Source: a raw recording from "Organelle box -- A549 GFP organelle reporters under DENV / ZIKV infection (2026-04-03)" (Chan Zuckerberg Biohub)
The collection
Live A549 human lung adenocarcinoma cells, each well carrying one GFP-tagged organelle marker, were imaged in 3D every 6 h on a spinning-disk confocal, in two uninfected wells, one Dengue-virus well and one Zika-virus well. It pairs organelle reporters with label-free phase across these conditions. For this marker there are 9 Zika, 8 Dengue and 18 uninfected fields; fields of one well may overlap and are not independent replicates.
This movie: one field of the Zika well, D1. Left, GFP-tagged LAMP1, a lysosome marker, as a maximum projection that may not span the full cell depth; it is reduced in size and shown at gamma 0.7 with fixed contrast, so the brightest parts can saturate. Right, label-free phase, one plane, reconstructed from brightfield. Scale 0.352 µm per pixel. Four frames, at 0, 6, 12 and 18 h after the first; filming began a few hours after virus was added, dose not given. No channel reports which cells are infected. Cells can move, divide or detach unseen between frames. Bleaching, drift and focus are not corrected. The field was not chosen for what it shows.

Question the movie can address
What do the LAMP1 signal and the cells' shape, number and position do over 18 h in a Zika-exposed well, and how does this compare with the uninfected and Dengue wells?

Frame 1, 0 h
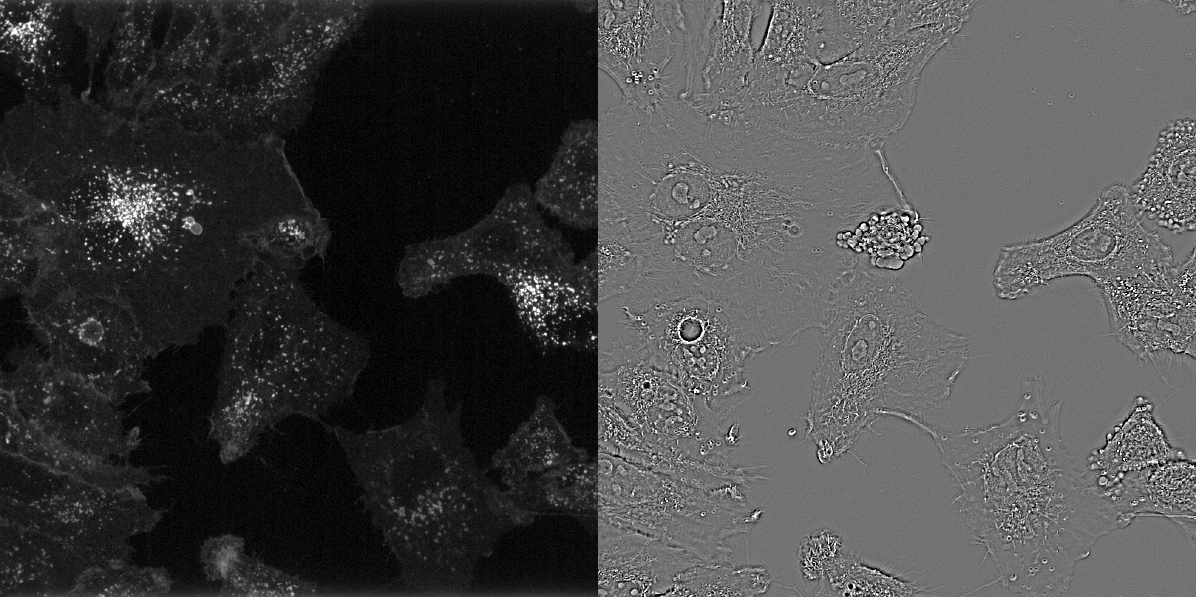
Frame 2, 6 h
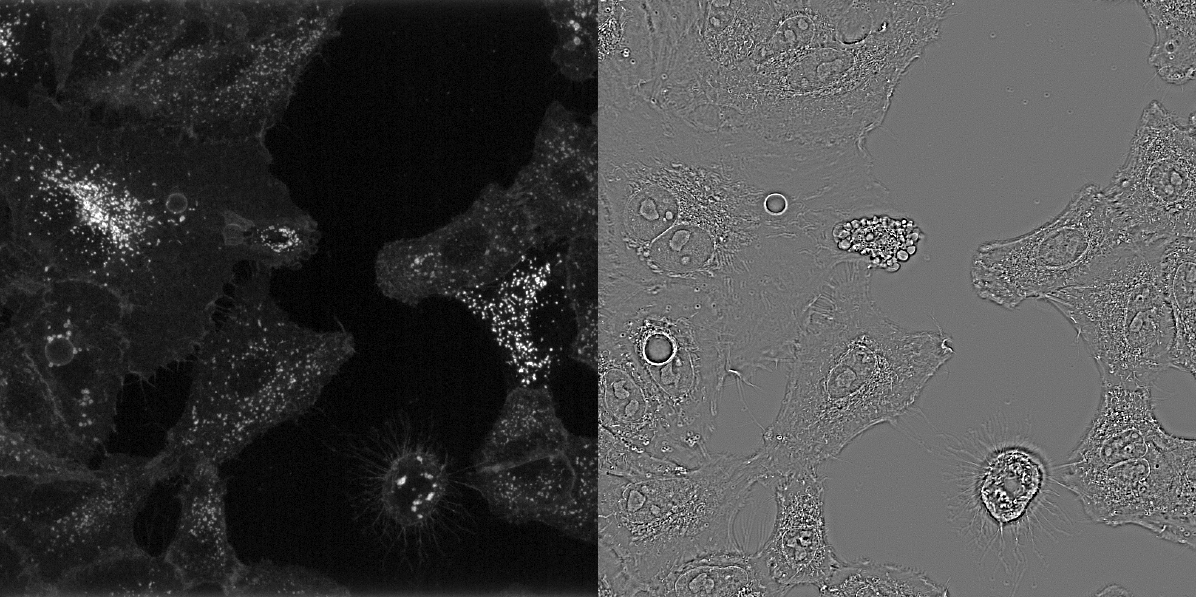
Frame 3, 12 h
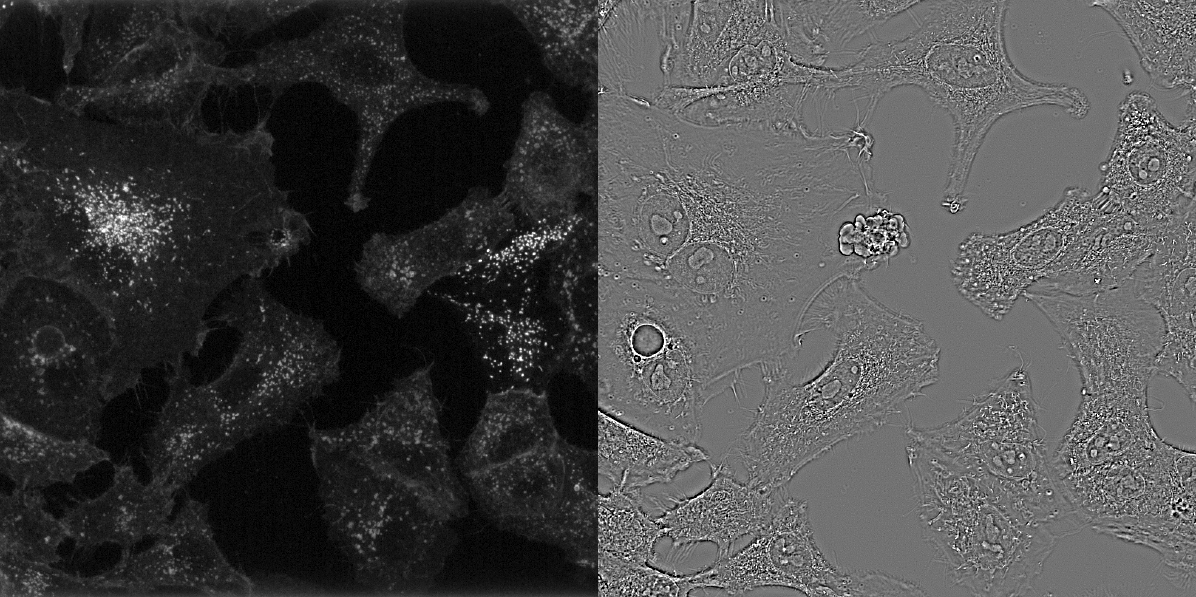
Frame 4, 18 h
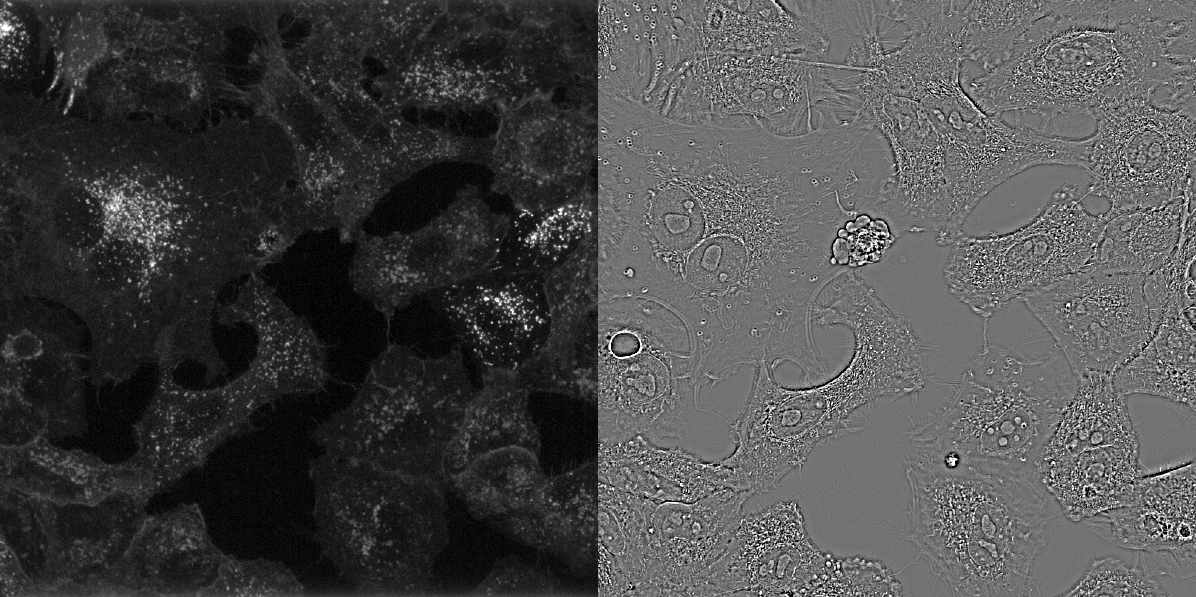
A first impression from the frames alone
A giant LAMP1-rimmed vacuole persists for 18 h while its phase appearance changes. One cell keeps the same large LAMP1-rimmed body in all four frames. It enlarges to 12 h, with puncta on its rim, and is less round at 18 h. Its interior in phase also seems to become darker and more uniform at 12-18 h. If phase sign is comparable between frames, the body is becoming more dilute, as expected for a fluid-filled swollen endolysosome or macropinosome, or for digestion of engulfed material. Slow growth without resolution would suggest that fusion and fluid entry exceed tubulation and fission. A smaller ring in an uninfected field argues against a strictly viral cause.

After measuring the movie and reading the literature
A giant lysosome-coated bubble seen over 18 hours
One lung cancer cell in a Zika-exposed well shows, in all four frames over 18 hours, what is probably the same large lysosome-membrane-coated bubble; it looks about 8 micrometres wide at first, 11 at 12 hours and a little smaller at 18 hours, its contents show no clear late dilution, and nothing links it to the virus.

First, what is missing. No z stack, fluid tracer, acidity probe, labelled neighbours or infection marker exists here, so the origin, mechanism and viral cause of this body are untested.

Lysosomes are usually far smaller than a nucleus. One cell in this Zika-exposed field carries a much larger body ringed by the lysosome marker LAMP1. It is seen in 4 of 4 frames; that it is the same body each time is inferred from its surroundings.

Its outline grows to 12 h. The phase edge measures 8.0, 10.2, 11.1 and 9.4 µm. An ellipse fitted to the GFP alone gives 7.8, 9.9, 11.15 and 10.1 µm. As a sphere, volume rises 2.5-3.3-fold to 12 h and then falls 26-40%, though a change of height or focus could produce the fall. "Slow growth without resolution" therefore holds only to 12 h.

The claimed darkening at 12-18 h is not found. At equal depth inside the true contour, phase is 121, 118, 120 and 124. One measurement leans the other way: the deepest core is brighter at 0 h (145, then 126, 123, 130), on 11 pixels, and a smaller vacuole's core is no brighter, so size alone may not explain it. Loss of contents before 6 h stays possible. The filtered phase image cannot give absolute dilution; only the edge suggests a body less dense than cytoplasm.

The best explanation is a fluid-filled late endosomal or lysosomal vacuole (about 70%), with the vacuole of an engulfed body next (20%). The maximum projection could add puncta to the rim or a dome across it, but is unlikely to create the ring, since the single phase plane shows the same outline.

Nothing links it to Zika. It is there in the first frame, in one cell. No rimmed body of at least 6.3 µm appears in 0 of 5 other movies, two of them also Zika. The detector recovers 100 of 100 pasted copies of that size but 0 of 20 about 4 µm wide. An uninfected cell holds a large oval lucent body whose LAMP1 rim is no better than chance. One field against five is no comparison of conditions.

A neighbouring cell has a 6.4 µm rimmed vacuole at 6 h that is gone at 12 h, so 1 of 2 such bodies in this field persists.

Nearest opened work is on drug-swollen late endosomes and lysosomes, which mostly clear within 8 h of washout; LAMP1-positive macropinosome vacuoles that fail to dissipate are also described. The record reports nothing. What remains new is one example seen over 18 h with no vacuole-inducing drug stated.

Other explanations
1. Late vacuole of an engulfed cell or apoptotic body (20%). For: engulfed-cell vacuoles acquire LAMP1; debris is nearby; the core is brighter and less uniform at 0 h (11 pixels). Against: no recognisable cell contents in 4 of 4 frames, and the body grows to 12 h.
2. Extracellular bead, droplet or gas bubble wrapped by membrane (5%). Against: about 40% wider by 12 h, less round at 18 h, LAMP1 vesicles docked. Without z it is not excluded.
3. Zika as sole cause (5% or less). In print, Zika vacuoles are ER-derived and massive in extent. Here there is one persistent body in one of three Zika fields, already there at the first frame; infection of the cell unknown. The controls neither support nor refute a rare viral effect.
4. Projection, focus or display artefact. The projection can merge rim, dome and puncta: this may give the high GFP inside the ring at 0 h and the 1.37 GFP aspect at 18 h. It is unlikely to make the ring, because the single phase plane shows the same outline. Focus can shift the measured diameter and interior grey; the late size fall is the most exposed to it. No averaging was applied; four frames cannot show loss and re-formation in the gaps.

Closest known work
Nearest opened: PMC10803372, drug-induced swollen late endosomes/lysosomes in DU145 cells, all Rab7-coated and a smaller fraction with Rab9 and/or LAMP1; fluid entry with reduced fission; most cells normal within 8 h of washout. Same: lucent vacuoles, some LAMP1-bearing, that swell and resolve. Differs: drug, whole population. Left as new: only that one such body is seen over 18 h in a cell with no vacuole-inducing drug stated.
PMC4329815 (opened at passages): review of methuosis; phase-lucent LAMP1-positive macropinosome vacuoles that fail to dissipate. Differs: induced, many per cell, cells die.
PMC9267113 (opened at selected words): A549 vacuolated by jaspine B. Same line, drug-induced.
PMC9555206 (opened at passages): Zika vacuoles in neural progenitors, citing ER-derived vacuoles elsewhere. Differs: frequent, not LAMP1-defined.
PMC10907354 (opened at passages): LAMP1 on entotic vacuoles. Differs: contains a cell.
PMC8610251 (abstract only): PIKfyve inhibition and lysosome coalescence.
PMC11581322 (abstract only): BK polyomavirus, transient vacuoles.

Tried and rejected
Interior darkening at 12-18 h: not found. My own explanation that the 0 h look is only a size effect: weakened by the small vacuole's core of 119-126. GFP size measured near the phase edge as independent proof: replaced by a free ellipse fit. Circular depth profile at 18 h (edge value 88): an artefact of the oval shape, corrected with the true contour (28). Strict detector missed the 18 h body; the relaxed one finds it. LAMP1-ring detector: 559 hits, mostly rings of puncta, unusable for counting. Uninfected oval body as a LAMP1-rimmed control case: rim not above chance. A check failed on formatting.

